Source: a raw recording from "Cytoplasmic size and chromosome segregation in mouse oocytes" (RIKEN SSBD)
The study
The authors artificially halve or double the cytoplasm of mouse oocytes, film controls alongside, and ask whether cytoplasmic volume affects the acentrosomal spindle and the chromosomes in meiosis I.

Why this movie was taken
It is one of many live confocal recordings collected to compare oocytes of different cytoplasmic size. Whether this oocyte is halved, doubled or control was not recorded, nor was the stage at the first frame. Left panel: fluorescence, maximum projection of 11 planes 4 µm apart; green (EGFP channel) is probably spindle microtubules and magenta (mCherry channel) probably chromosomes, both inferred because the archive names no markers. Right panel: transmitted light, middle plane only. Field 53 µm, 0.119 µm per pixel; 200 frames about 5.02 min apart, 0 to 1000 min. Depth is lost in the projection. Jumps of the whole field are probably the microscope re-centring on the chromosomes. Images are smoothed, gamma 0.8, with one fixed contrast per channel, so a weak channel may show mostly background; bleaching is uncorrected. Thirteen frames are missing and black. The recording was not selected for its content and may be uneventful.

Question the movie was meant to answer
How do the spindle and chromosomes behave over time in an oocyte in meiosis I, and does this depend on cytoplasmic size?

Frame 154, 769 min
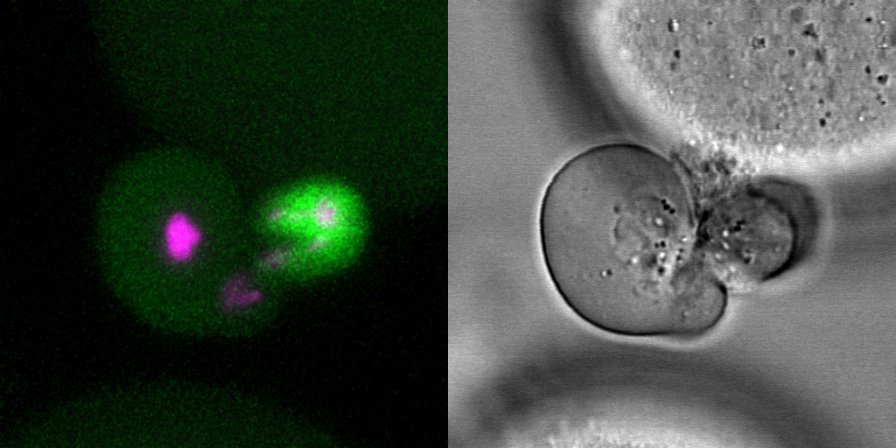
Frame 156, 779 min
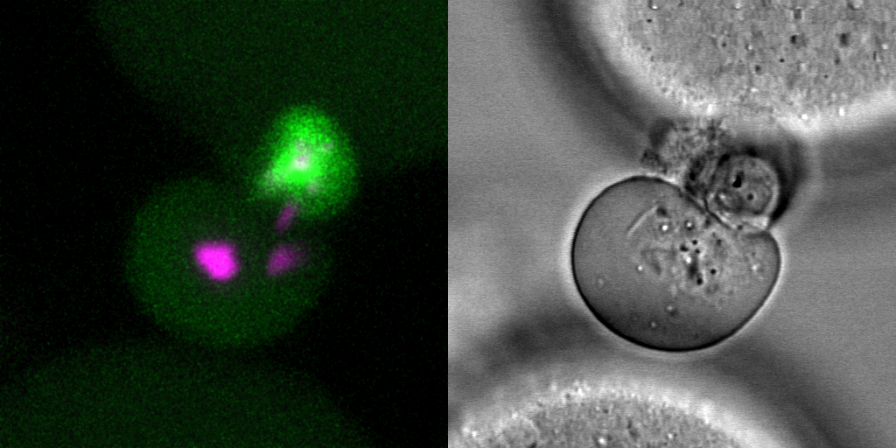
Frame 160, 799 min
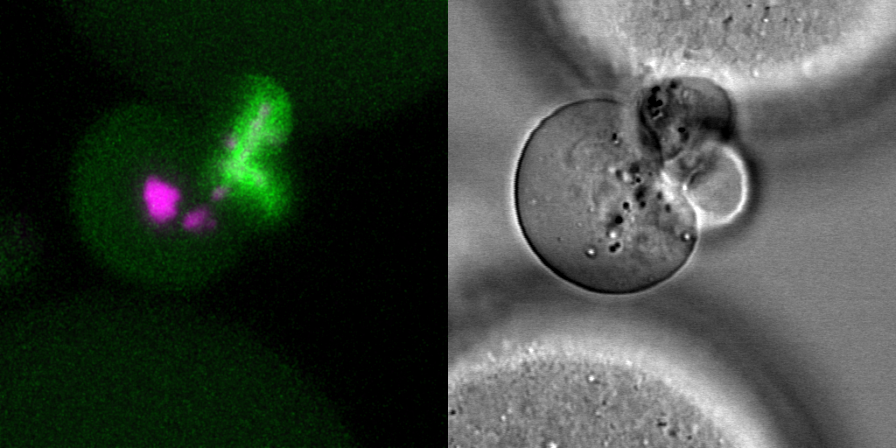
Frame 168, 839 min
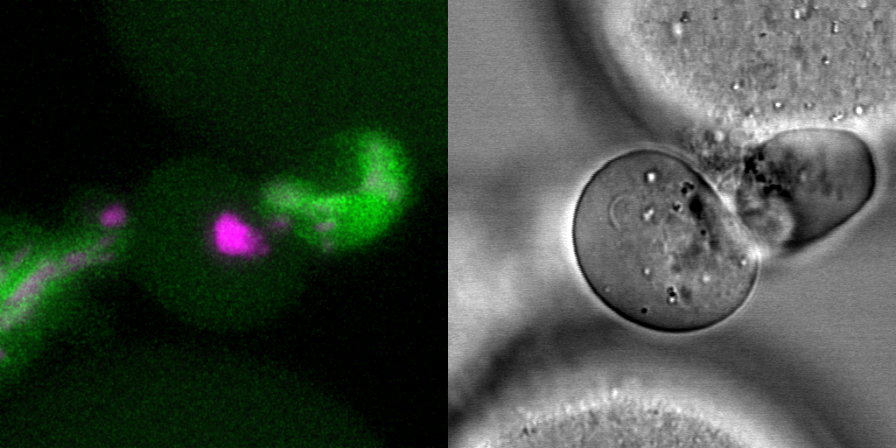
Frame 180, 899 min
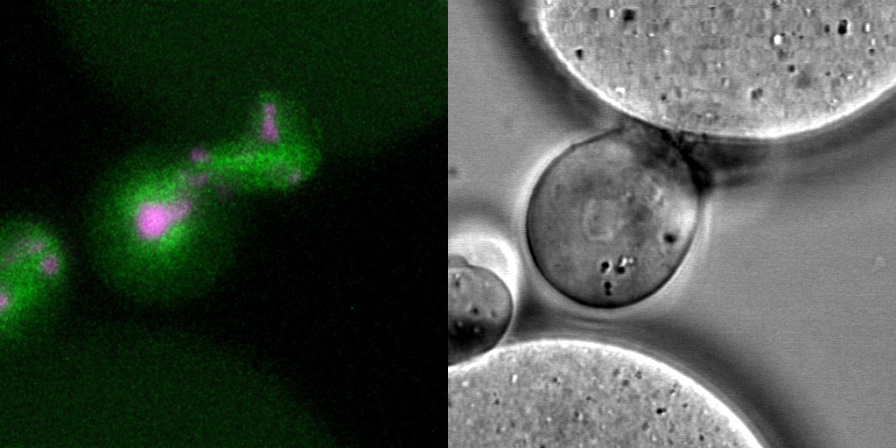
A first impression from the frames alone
A natural exchange experiment: chromatin loses microtubules in one half and regains them when the halves reconnect. Seen: at 769-779 min chromatin from the smaller part's lobe comes to lie inside the larger part's outline and has no detectable microtubules. From 854-884 min the smaller part's array reaches the larger part's previously bare chromatin. Microtubules then surround that chromatin, while the rest of the larger part brightens little. Known: chromatin-driven microtubule assembly needs an M-phase cytoplasm, and in cell fusions M-phase cytoplasm can dominate. Inference: the local cytoplasm, not the chromatin, sets whether microtubules assemble, and the dominant half reversed between the two contacts. The first contact may have delivered little M-phase activity and the second an intact array. Simple sliding of existing microtubules is the main alternative for the second event.

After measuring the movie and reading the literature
Polar body halves lose and regain microtubules
In one divided mouse polar body, a few chromosomes drawn into the half without a spindle were left without microtubules, and about 90 minutes later the other half's microtubules moved in and surrounded all the bare chromosomes there; why this happens was not tested.

The cause could not be tested: there is no CDK1 reporter, EB3, membrane label, tracer or z-stack. What follows is one polar body with one loss and one regain.

After anaphase I this oocyte's first polar body divides into two unequal parts joined by a neck. The larger part loses its own microtubules gradually: green around its chromatin falls to cytosol level by 723 min, a strand through the neck vanishing last. The smaller part keeps a bright array.

In the first exchange, a lobe of the smaller part carrying chromatin is absorbed by the larger part. Green around that chromatin falls from about 72 to 23 units between 738 and 768 min, and single-plane transmitted light shows the outlines becoming continuous. The bare fragment later joins the main chromatin. Against the reader's account, the smaller part's core keeps its summed green and the larger part's cytosol shows no lasting rise. The array may simply have retracted and left chromatin behind.

In the second exchange, 0 of 24 sectors around the main chromatin carry microtubules at 844 min, 9 at 859 and 24 at 874, filling from the side nearest the array's bright tip. A lobe merges at the neck, and the array ends as two foci beside the chromatin. Cytosol far away rises only from 22 to 31-37 units. Measured with one mask, bright green moves from the rest of the body to the chromatin while the total changes by 2% between frames 170 and 183, with an 18% bump at frame 176. This favours transfer and reorganisation of an existing array, with perhaps some new assembly.

The display could distort parts of this. A maximum projection is not additive over depth, so these sums are not a mass balance; 2-8% of core pixels saturate at frames 154-157; overlap can explain early signal at frames 168-172. It is unlikely to produce the loss at 154-169 or the filling of all sectors, because the halves change oppositely in the same frames and outlines merge in a single plane.

One undivided polar body filmed the same day kept its spindle in all 12 sampled frames. None of three other movies repeats the exchange or could test it. The nearest opened paper fused MII with GV oocytes and saw spindles around MI chromosomes in 10 of 10. New here is only the spontaneous setting inside one polar body. The observation stands; a reversal of cytoplasmic dominance does not.

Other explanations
1. Sliding or pushing-in of the existing array alone, perhaps with microtubule-organising centres, explains event 2. For: near-to-far order and a nearly constant whole-body total. Against its being only sliding: the two-focus end state, itself possible by rearrangement. About 40% as sole cause.

2. In event 1 the array retracted into the smaller part and left chromatin behind. For: the core's summed green did not fall (1,127 thousand at 148, 1,145 at 154, 1,172 at 155) as the lobe lost its green, and the larger part's cytosol showed no lasting rise (28 at 148, 29 at 154). Against: core sums are uncertain because 2-8% of core pixels saturate at 154-157 and compaction or rotation alters a maximum projection. About 55%.

3. The larger part's cytoplasm disassembled the lobe's microtubules. For: timing matches absorption. Against: no lasting cytosol rise. About 35%.

4. M-phase activity spreading through the neck started new assembly in event 2. For: the far side and cytosol rise later, and the total rises 18% at frame 176. Against: no ring rise before the tip arrived. About 25%; can combine with rival 1.

5. Overlap in projection without fusion. Against: outlines merge in single-plane transmitted light in both events, and the fragment joins the main mass. About 7%, though overlap can explain early signal at frames 168-172.

6. The larger part was degenerating. For: compact bare chromatin. Against: smooth outline, later array. About 15%.

7. Bleaching or focus. Against: the two halves change oppositely in the same frames. Under 3%.

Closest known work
Nearest opened: PMC7253481 (passages read). MII mouse oocytes were electrofused with GV oocytes carrying EGFP-Map4 and H2B-mCherry; nuclear envelope breakdown was presumed to be induced by MII factors, and a bipolar spindle formed around MI chromosomes in 10 of 10. Same: spindle formation around chromosomes after M-phase cytoplasm is supplied. Different: whole oocytes and deliberate fusion. Left as new: a spontaneous case between two halves of one polar body, with a loss before a regain, seen once and with cause untested.

PMC3179692 (passages read): DNA beads or chromosomes induce spindles in MII eggs. Same: chromatin suffices in permissive cytoplasm. Different: no exchange between compartments.

PMC6168559 (abstract only): Cdk1 inactivation and polar body extrusion, not later polar body fate. Other searches found no report of this exchange.

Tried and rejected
Withdrawn from my first draft: 'the smaller part loses more green than the larger gains'. It compared two different masks; with one mask the total is nearly unchanged. Even this is not a mass balance, because a maximum projection is not additive over depth. Total at frame 180 (1,111 thousand) is low and not explained. Circle fits were too noisy to prove volume transfer (radius 9.2-10.6 µm at 145-148, 11.5 µm at 155-156, inflated by the lobe at 150-153). Far-cytosol values before about frame 143 may include pixels outside the cell. Values after about frame 187 were not used, as another oocyte enters the field.

